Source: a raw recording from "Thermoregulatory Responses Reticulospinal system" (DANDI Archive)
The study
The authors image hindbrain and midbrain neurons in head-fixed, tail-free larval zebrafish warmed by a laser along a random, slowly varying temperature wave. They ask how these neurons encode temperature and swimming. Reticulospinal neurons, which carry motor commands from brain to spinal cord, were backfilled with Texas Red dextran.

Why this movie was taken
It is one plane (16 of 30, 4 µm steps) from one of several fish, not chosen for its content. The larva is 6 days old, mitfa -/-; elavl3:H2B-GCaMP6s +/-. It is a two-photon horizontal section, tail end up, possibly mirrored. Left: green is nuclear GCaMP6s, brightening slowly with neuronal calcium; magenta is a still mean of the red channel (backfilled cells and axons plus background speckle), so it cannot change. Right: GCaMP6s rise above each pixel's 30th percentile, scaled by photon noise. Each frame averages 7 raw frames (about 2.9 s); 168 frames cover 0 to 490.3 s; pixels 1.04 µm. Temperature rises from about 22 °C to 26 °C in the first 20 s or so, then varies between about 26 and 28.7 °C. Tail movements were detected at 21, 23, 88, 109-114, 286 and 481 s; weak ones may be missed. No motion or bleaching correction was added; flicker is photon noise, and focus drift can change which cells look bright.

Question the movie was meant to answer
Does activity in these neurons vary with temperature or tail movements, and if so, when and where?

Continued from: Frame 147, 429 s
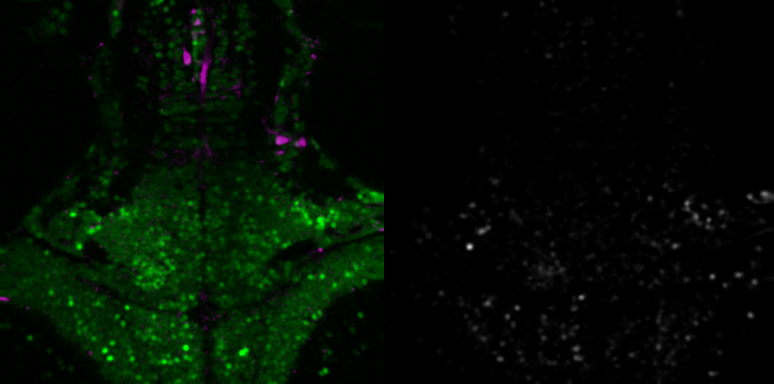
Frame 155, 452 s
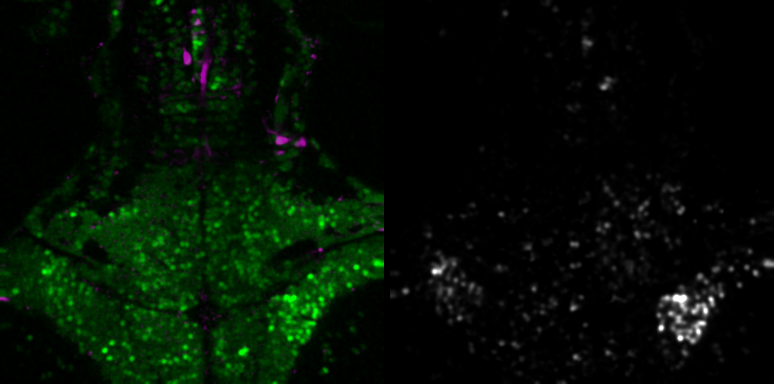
Midbrain neurons opposite the favoured hindbrain side fire twice from overlapping territory. A small group starts at 432 s, peaks at about 435 s and is nearly gone by 443 s; a larger, denser assembly is active by 449 s and spreads laterally along the boundary by 452 s. A bright pair from the first event appears to reactivate, which suggests recurrent excitation among partly shared, probably tectal, neurons. The favoured side's lateral midbrain joins only at 452 s, so coupling between sides or a shared input reaching them unequally is possible.

Meanwhile the favoured compact hindbrain group fades, and rostral neurons opposite rise from about 432 s, so the bias switches sides again without detected swimming. The fish warms from about 26.9 to 28.0 °C over the same 20 s, so warmth may help raise that side. There, one caudal nucleus beside the midline brightens by 437 s and a few neighbours join by 452 s; another small group lights up near the midline farther caudally. This local activity, far weaker than during detected swims, may be subthreshold motor drive or a missed weak swim, so caudal firing is not strictly tied to detected movement.

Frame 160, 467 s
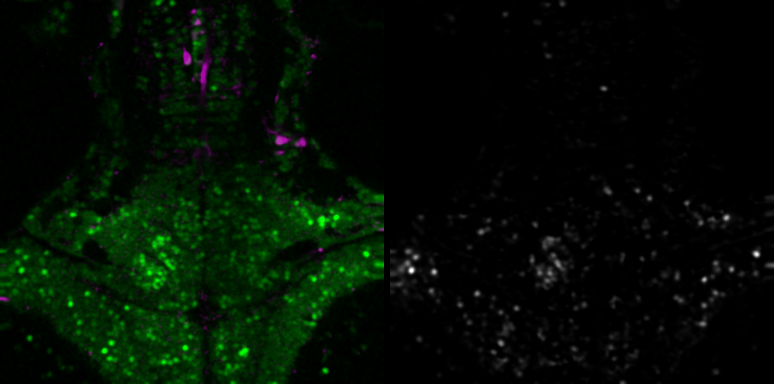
The rostral hindbrain switches its bias back to the originally favoured side, with no tail movement detected. Neurons on the opposite side, active at 452 s, mostly fade by 461 s as the favoured side's compact group gathers; that group then strengthens and spreads toward the caudal hindbrain by 467 s. This handover fits competition between the two sides, perhaps the mutual inhibition suggested for a turn-biasing circuit in other larvae [PMC4841782]. It also falls within a cooling swing from about 28.0 to 26.8 °C, so loss of warmth on the fading side could contribute. The caudal group beside the midline shrinks to one weak nucleus as the opposite side quiets, consistent with that side's drive subsiding without a swim. Because this compact group also peaked near 417 s without a swim, its return does not by itself predict movement.

The large midbrain assembly opposite shuts down from its medial part outward: that part dims by 458 s, while a lateral string along the boundary brightens at 455–458 s and outlasts it. The favoured side's smaller assembly likewise gives way to more lateral nuclei by 461 s. Sequential recruitment of neighbouring tectal neurons is likely. Individual nuclei hold position throughout, which argues against drift.

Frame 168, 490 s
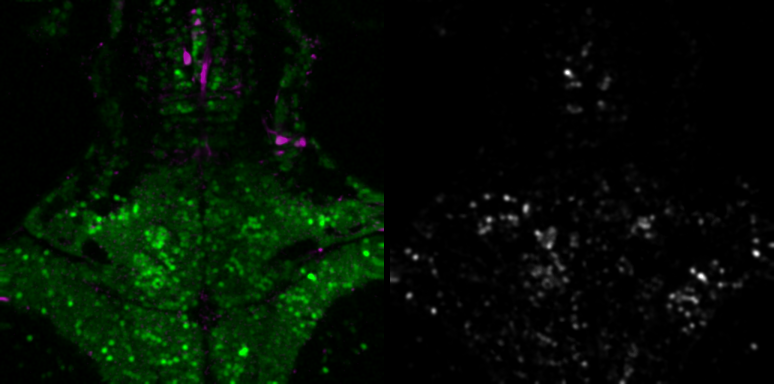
The larva's last detected movement (481 s) switches the hindbrain back into its swim-associated state, without the broad buildup seen before 286 s. The favoured side's compact rostral group stays active but does not climb from 467 to 479 s, then brightens and spreads at 481 s. A few neurons in that side's lateral wing switch on from 470–476 s, before the movement, as the fish warms from about 26.8 to 27.9 °C. Some of them also rose at 9–15 s and in later rewarmings, so they more likely report warming than early motor drive.

Caudal nuclei beside the midline join on both sides at 481 s, led by the favoured side by 487 s. Both clusters remain visible at 490 s, longer than after 286 s, so firing may continue or a weak bout was missed. Rostral activity then becomes more bilateral, and a midbrain assembly opposite appears by 487 s, after the movement.

Across the recording, caudal clusters follow movement most closely, whereas rostral and midbrain groups also fire without detected swims. Sparse neurons, many of them lateral in the rostral hindbrain, follow warming, and others, there and in the midbrain, follow cooling; no group clearly follows temperature itself.

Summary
The larva's hindbrain turns sensory and internal drive into swim commands, while midbrain neurons, probably tectal, fire in local assemblies. Near 22 °C, activity was already patchy. During warming (9–15 s), some lateral rostral hindbrain neurons rose and many midbrain neurons faded; drift and scan onset may contribute to the fading.

Around the movements at 21–23 s, rostral hindbrain neurons and a caudal cluster beside the midline fired, mostly on one side. Similar swim-associated states came near 88, 109–114, 286 and 481 s; the caudal response was weak at 88 s, spread to the second side at 115–117 s, and favoured the opposite side after 286 s. Each state whose decay was filmed faded over roughly 6–15 s, partly reflecting nuclear calcium clearance.

Between swims, rostral hindbrain bias changed sides (144, 206, 452, 467 s), and midbrain assemblies switched on for seconds to tens of seconds beside the hindbrain boundary, at several sites on both sides (for example 47, 65–68, 103, 159–170, 191, 223, 264, 388, 449 s). The few backfilled neurons could not be followed individually.

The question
Yes for movement, and in part for temperature. Caudal clusters beside the midline respond most selectively to tail movement (23, 112–117, 288, 481–490 s), and rostral hindbrain and medial midbrain neurons respond more broadly (91, 288 s). Some rostral activity precedes movement (109, 282 s), but it also coincides with warming, and the compact rostral group peaked near 417 s with no detected swim, so it does not reliably predict one. Weak caudal firing at 437–452 s and possible missed bouts limit even the caudal link; command and feedback cannot be separated.

Temperature acts mainly through its rate of change. The 25 lateral rostral hindbrain neurons that rose at 9–15 s went on, as a group, to follow later warming outside swims (correlation with warming rate 0.54; at most 0.28 when the temperature record was shifted in time), with rises near 58, 162, 275, 377 and 474 s. Other sparse neurons, in the lateral hindbrain and midbrain, followed cooling, clearest near 250, 367 and 411 s; cells chosen in either half of the recording still followed it in the other (about 0.6, against 0.3 by chance). No more neurons followed absolute temperature than chance allows. One other larva showed the same rate signals more strongly; a second, with more drift, did not. Later movements began at 27.6–28.6 °C, but about half the recording was that warm, so five episodes cannot show that heat triggered them.

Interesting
1. Warming and cooling appear to drive different sparse neurons, intermingled in the lateral hindbrain. A circuit comparing them could tell the fish whether conditions are improving or worsening. Fairly sure of the rate signals in this fish, unsure how general they are. Test: repeat the same temperature wave, correct motion in three dimensions, and separate rate from level with steps and ramps.

2. Caudal clusters on the two sides start at different times (112–117 s) and favour different sides in different episodes. They may carry direction-specific turn signals. Moderately sure of the side difference, unsure of its meaning; tissue roll could contribute. Test: relate registered single-cell activity to tail angle, then ablate one cluster.

3. Rostral hindbrain bias changes sides over tens of seconds without detected swims. This could be the turn-biasing region known from other larvae, whose turn-related calcium decays over 5–10 s [PMC4841782] and whose persistence shortens with warming [PMC10171858]. Here left–right opposition outside swims was weak (correlation about −0.3). Low to moderate confidence. Test: record for longer at constant temperature and silence one side.

4. Midbrain neurons near the boundary form recurring assemblies with shifting membership, sometimes recruiting neighbours in sequence (455–458 s). In other larvae, compact tectal assemblies arise without sensory stimulation or retinal input, and some precede tail turns [PMC6021757]. Fairly sure the assemblies are neuronal; less sure they are tectal or spontaneous. Test: register the volume to an atlas, image in darkness at fixed temperature, and stimulate single members optically.

